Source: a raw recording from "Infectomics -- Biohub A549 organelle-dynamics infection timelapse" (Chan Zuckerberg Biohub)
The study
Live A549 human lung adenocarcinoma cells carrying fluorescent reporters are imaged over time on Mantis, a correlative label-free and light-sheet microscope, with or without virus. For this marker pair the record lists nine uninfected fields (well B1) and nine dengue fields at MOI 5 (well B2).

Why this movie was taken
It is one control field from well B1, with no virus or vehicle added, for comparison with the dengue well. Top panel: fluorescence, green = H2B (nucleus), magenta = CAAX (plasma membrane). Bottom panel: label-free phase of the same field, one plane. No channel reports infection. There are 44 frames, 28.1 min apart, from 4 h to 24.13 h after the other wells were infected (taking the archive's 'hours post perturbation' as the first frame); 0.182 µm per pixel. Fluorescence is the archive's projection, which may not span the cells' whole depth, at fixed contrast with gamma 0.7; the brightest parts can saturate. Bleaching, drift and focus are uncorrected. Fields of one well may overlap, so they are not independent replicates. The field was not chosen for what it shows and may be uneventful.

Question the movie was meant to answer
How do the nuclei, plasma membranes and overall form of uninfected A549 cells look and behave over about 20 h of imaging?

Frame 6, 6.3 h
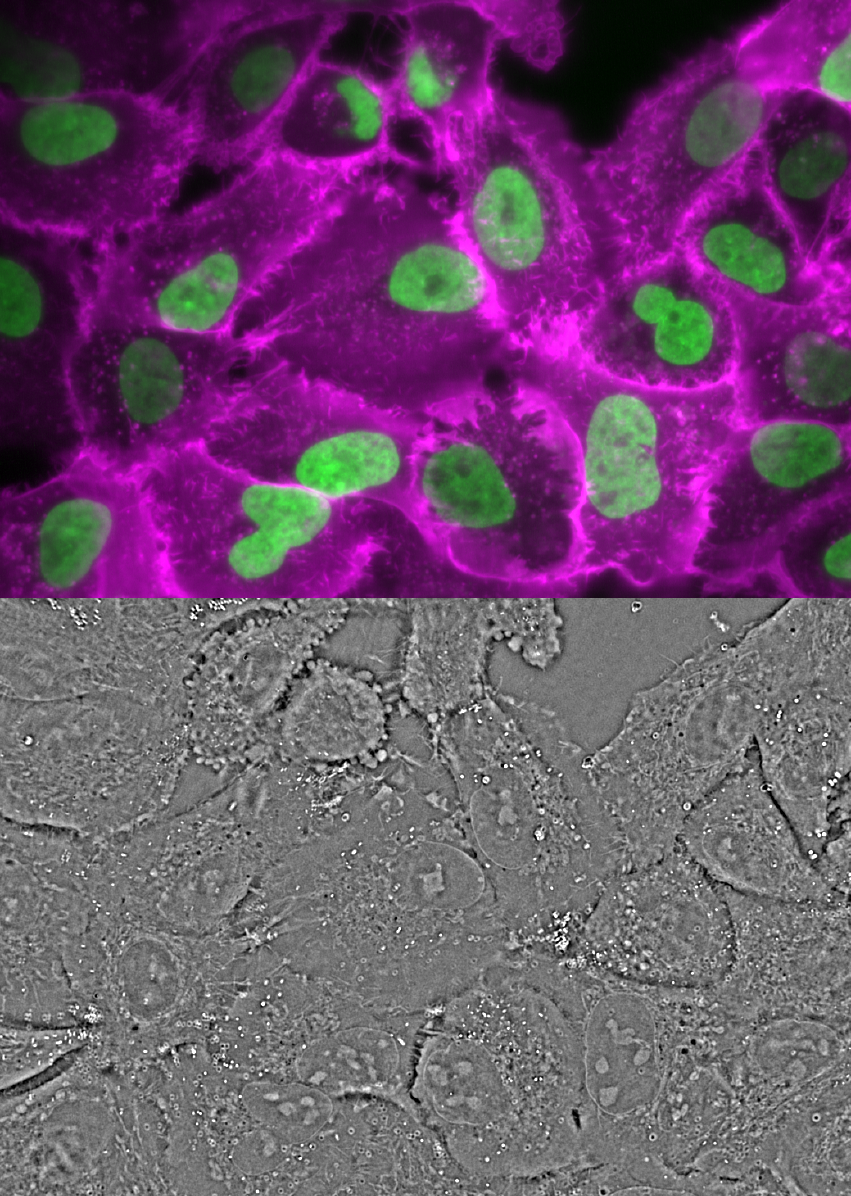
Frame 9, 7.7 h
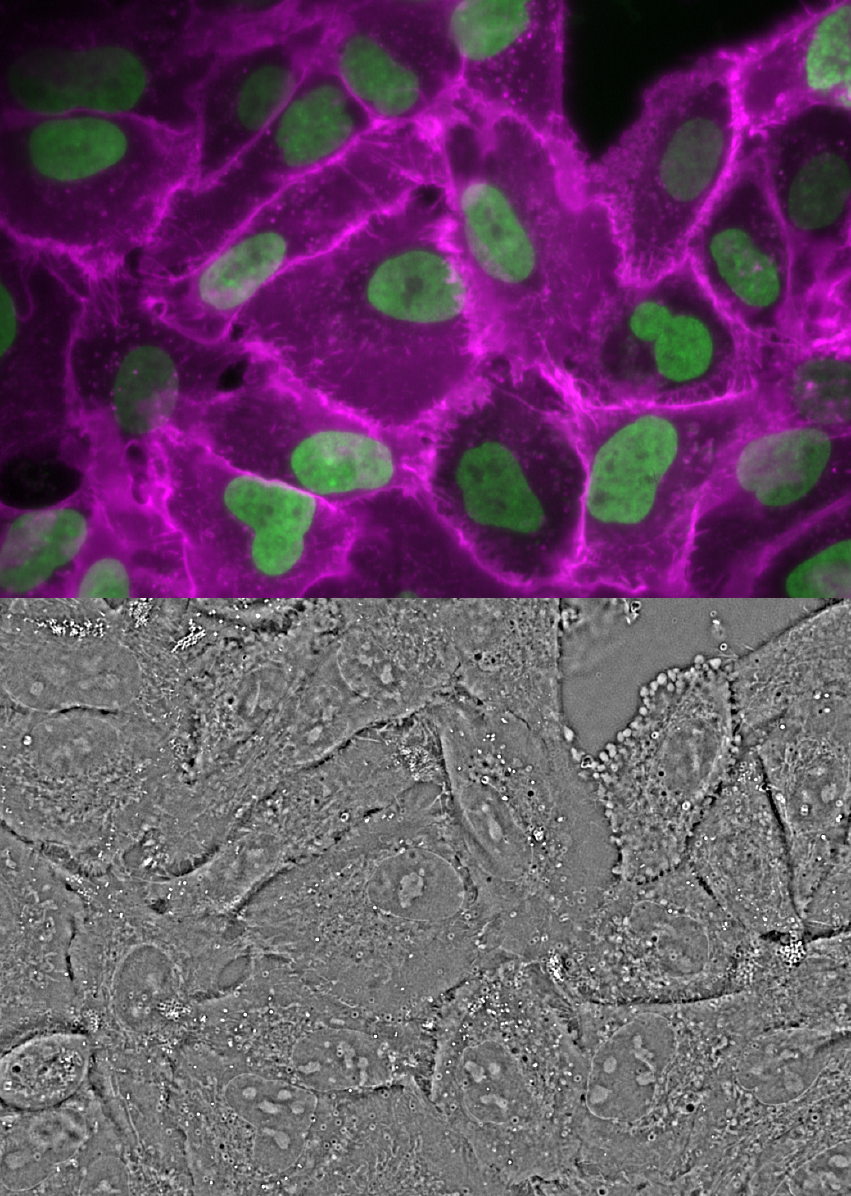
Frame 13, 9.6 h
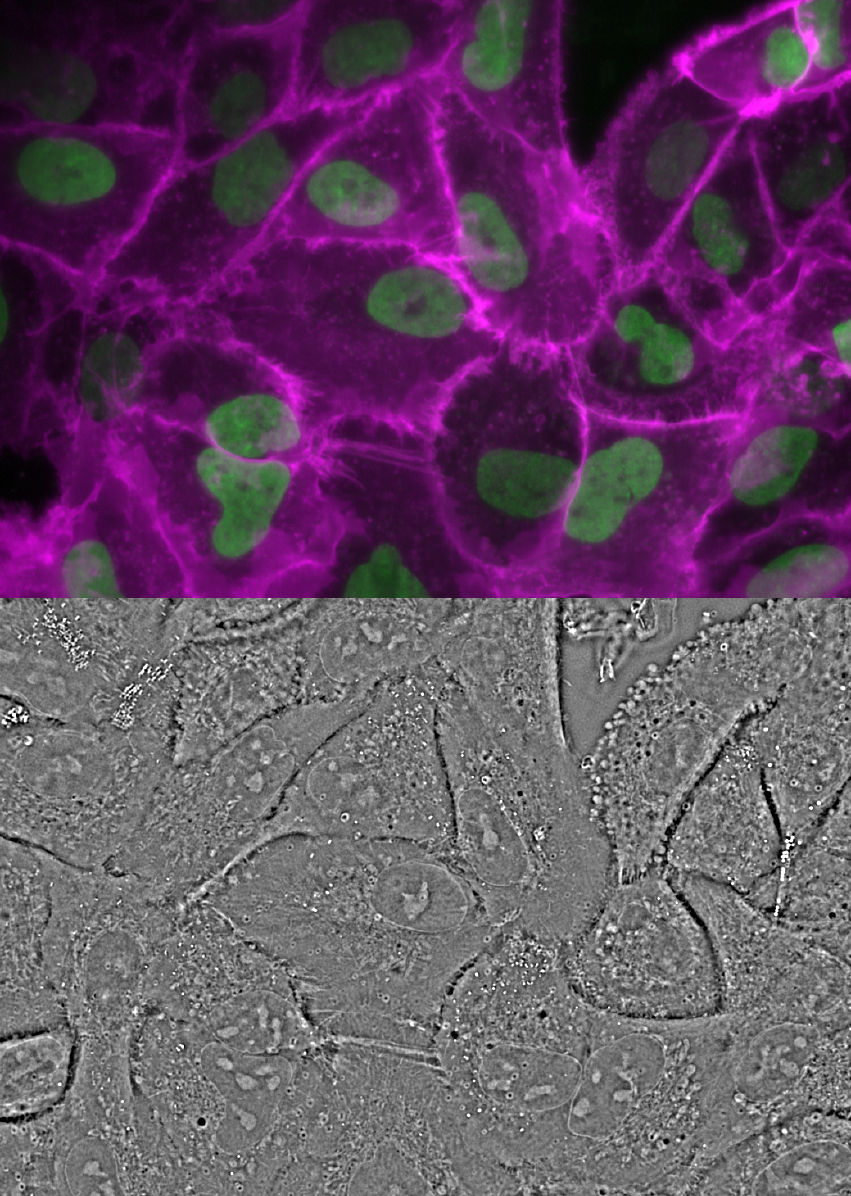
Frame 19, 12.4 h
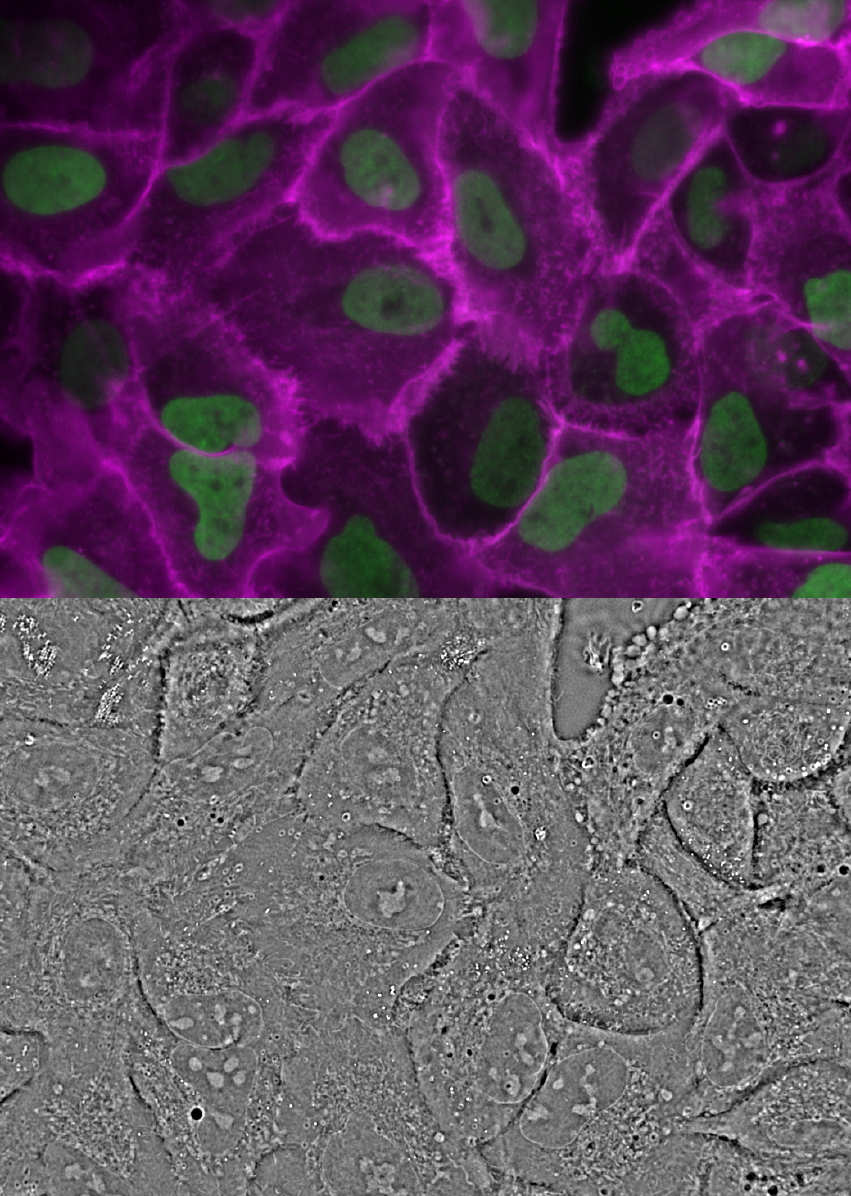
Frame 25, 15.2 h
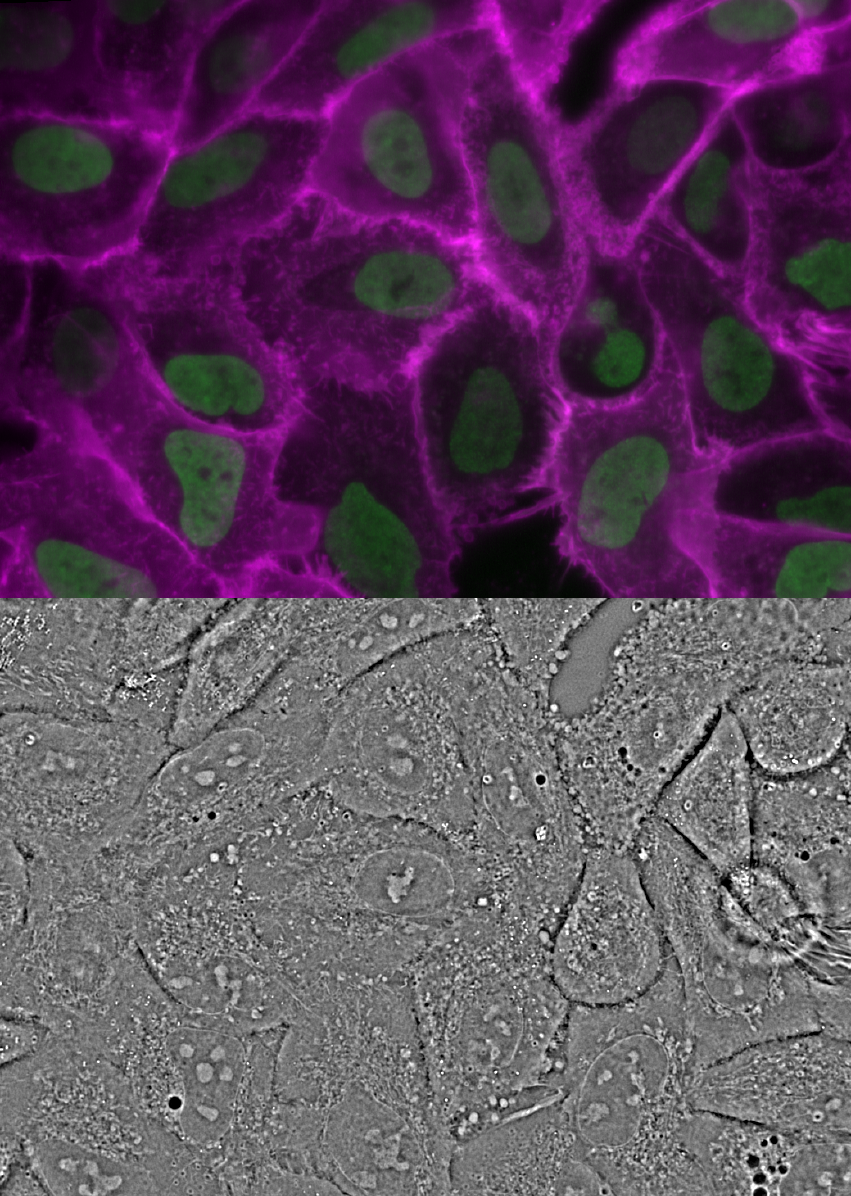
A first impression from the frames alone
A large-and-small H2B pair lasts about 18 h and becomes increasingly separate without mitosis. The bodies are broadly joined at 5.9-8.2 h, have a narrow neck around 12-14 h, and look like two round bodies by 21.8-24.1 h. There is no rounding or condensation. The smaller body dims and returns, so focus contributes. Interphase separation of a lobe, a large micronucleus abutting the nucleus, or a lobe rotating out of plane would all fit. True interphase fission of a nucleus would be unusual. Persistence and changed outline are seen; separation is not proven.

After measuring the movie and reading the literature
Dumbbell nucleus thins at its waist for hours
In one uninfected lung cancer cell, a nucleus made of a large and a small part shows a waist that becomes thinner, with reversals, over about 18 hours without cell division, but the flattened film cannot show whether the parts were ever truly joined or ever came fully apart.

The deciding tests are missing: no z-stack, lamin marker or photobleaching is available, so neither continuity at the start nor separation at the end can be established. What follows is one cell (1 of 1) in a projection.

Seen: a compact uninfected A549 cell carries a large-and-small H2B pair from frame 4 to 44, without rounding or condensation. The small body is about 7 µm across and holds 26-31% of the projected H2B at frames 6-24, too large for a typical micronucleus. The waist is about 6 µm wide at frames 6-12, 4-5 µm at 13-22, and 0-7 px at 35-44, while centre spacing rises from 8.0 to 9.4 µm.

Against steady separation: the waist nearly vanishes at frame 26 and reopens to 25 px at 31. It follows the small body's visible area as strongly as time (rho 0.80 and -0.76). Frames 39-44 all have thinner waists than frames 23-24 at similar area, but frame 29 has a wide waist at smaller area. The projection may not span the cell, so a neck tilting out of the slab, or overlap of two bodies, could produce much of this appearance.

One nucleus at first? Probably. H2B levels match, the early junction is broad and seamless, and the phase outline appears to follow both lobes at frames 9-10. But a pair in field_B_1_002001 looks joined for hours, parts at frames 38-43 inside one cell, and touches again at 44. Its unequal H2B suggests two nuclei all along. Apparent joining here is not proof of continuity.

Split at the end? Undecided. Against simulated separate discs, two of four late frames have excess signal (36, 42) and two fit separation (39, 44). Narrow gaps in the 002001 pair leave 0.21-0.51 of the dimmer body's level, close to the target's late 0.44-0.58. Neither a remaining link nor a cut is shown.

Mechanism is untested. The nucleus lies against a neighbour's at frames 1-4 with membrane between, so the lobing might date from a recent division, but no mitosis was filmed.

In the five other movies opened, one pair parts and one further bud was followed; lobed nuclei in other stills were not tracked. The nearest paper opened, PMC13761373, reports long-lived interphase nuclear blebs; PMC10858565 reports amitotic division of drug-treated A549 cells. What remains new is one descriptive example of a large lobe with a varying waist in an untreated cell. The record has no paper.

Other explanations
1. Two unequal nuclei in one cell, touching or overlapping, then moving apart (about 0.25). For: the 002001 pair looks joined for hours (axial 0.78-1.03 in the contact frames used), parts at 38-43 and touches again at 44 inside one CAAX outline. Apparent joining in these projections does not prove continuity. Against: that pair differs in H2B (about 0.4-0.8, hand-placed centres) with distinct outlines, while the target's levels match and its early junction has no seam.
2. True interphase fission (about 0.15). For: thin late neck, both bodies round, spacing grows; frames 39 and 44 fit separate discs. Against: earlier reopening; the excess signal at frames 36 and 42; requires early continuity, which is also unproven.
3. Only rotation, focus or a slab that misses the neck, with no change of shape (about 0.1). For: rho 0.80 with visible area, wide neck at frame 29 despite small area, dimming of the small body. Against: frames 39-44 all have thin necks at areas similar to frames 23-24, and the outlines round up.
4. Attached micronucleus: unlikely at 7 µm and 26-31% of the projected H2B. 5. Mitosis or apoptosis: no rounding or condensation seen.

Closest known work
Nearest opened: PMC13761373 (passages): nuclear blebs typically form within 12 h after mitosis and often last until the next mitosis (13.1 h mean in HT1080). Same: long-lived interphase protrusion. Differs: blebs followed with NLS-GFP; no lobe with about a quarter of the projected H2B. Left as new: one descriptive A549 example with a large lobe and a varying waist.
PMC10858565 (opened, passages): live imaging of HeLa, A549 and primary tumour cells; binary fission or amitosis, in A549 under cisplatin. Differs: drug treatment and division of the cell; here the cell is untreated and undivided, and severing is unproven.
PMC5527285 (abstract only): actomyosin drives nuclear fragmentation after loss of PPP1R12A or PPP1CB. Differs: perturbed cells.
PMC3206950 (abstract only): interphase nuclear budding gives micronuclei on a thin chromatin stalk. Differs: micronucleus scale, broken lamina.
PMC11394378 (opened, passages): review of amitosis in polyploid giant cells. PMC7502055 (opened, passages): H2B-GFP tracking of micronuclei, most of which persist.

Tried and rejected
On re-checking, the claim that a chromatin link remained until about 23.7 h was withdrawn: frame 39 as well as frame 44 fits separate discs, and narrow gaps in 002001 give similar signal. Ridge values above 1 in 002001 are not used as evidence of contact, since they are divided by the dimmer body. A calibrated blur model for every late frame was not run. The automated solidity search picked up CAAX bleed-through and its counts were discarded; movies were surveyed by eye. Hand-placed centres in 002001 were off the bodies at frames 8, 10 and 31 and are not used. The first tracker drifted late; centres were re-derived. A cell taken up by another was not favoured: no CAAX ring. Searches gave mostly unrelated papers.

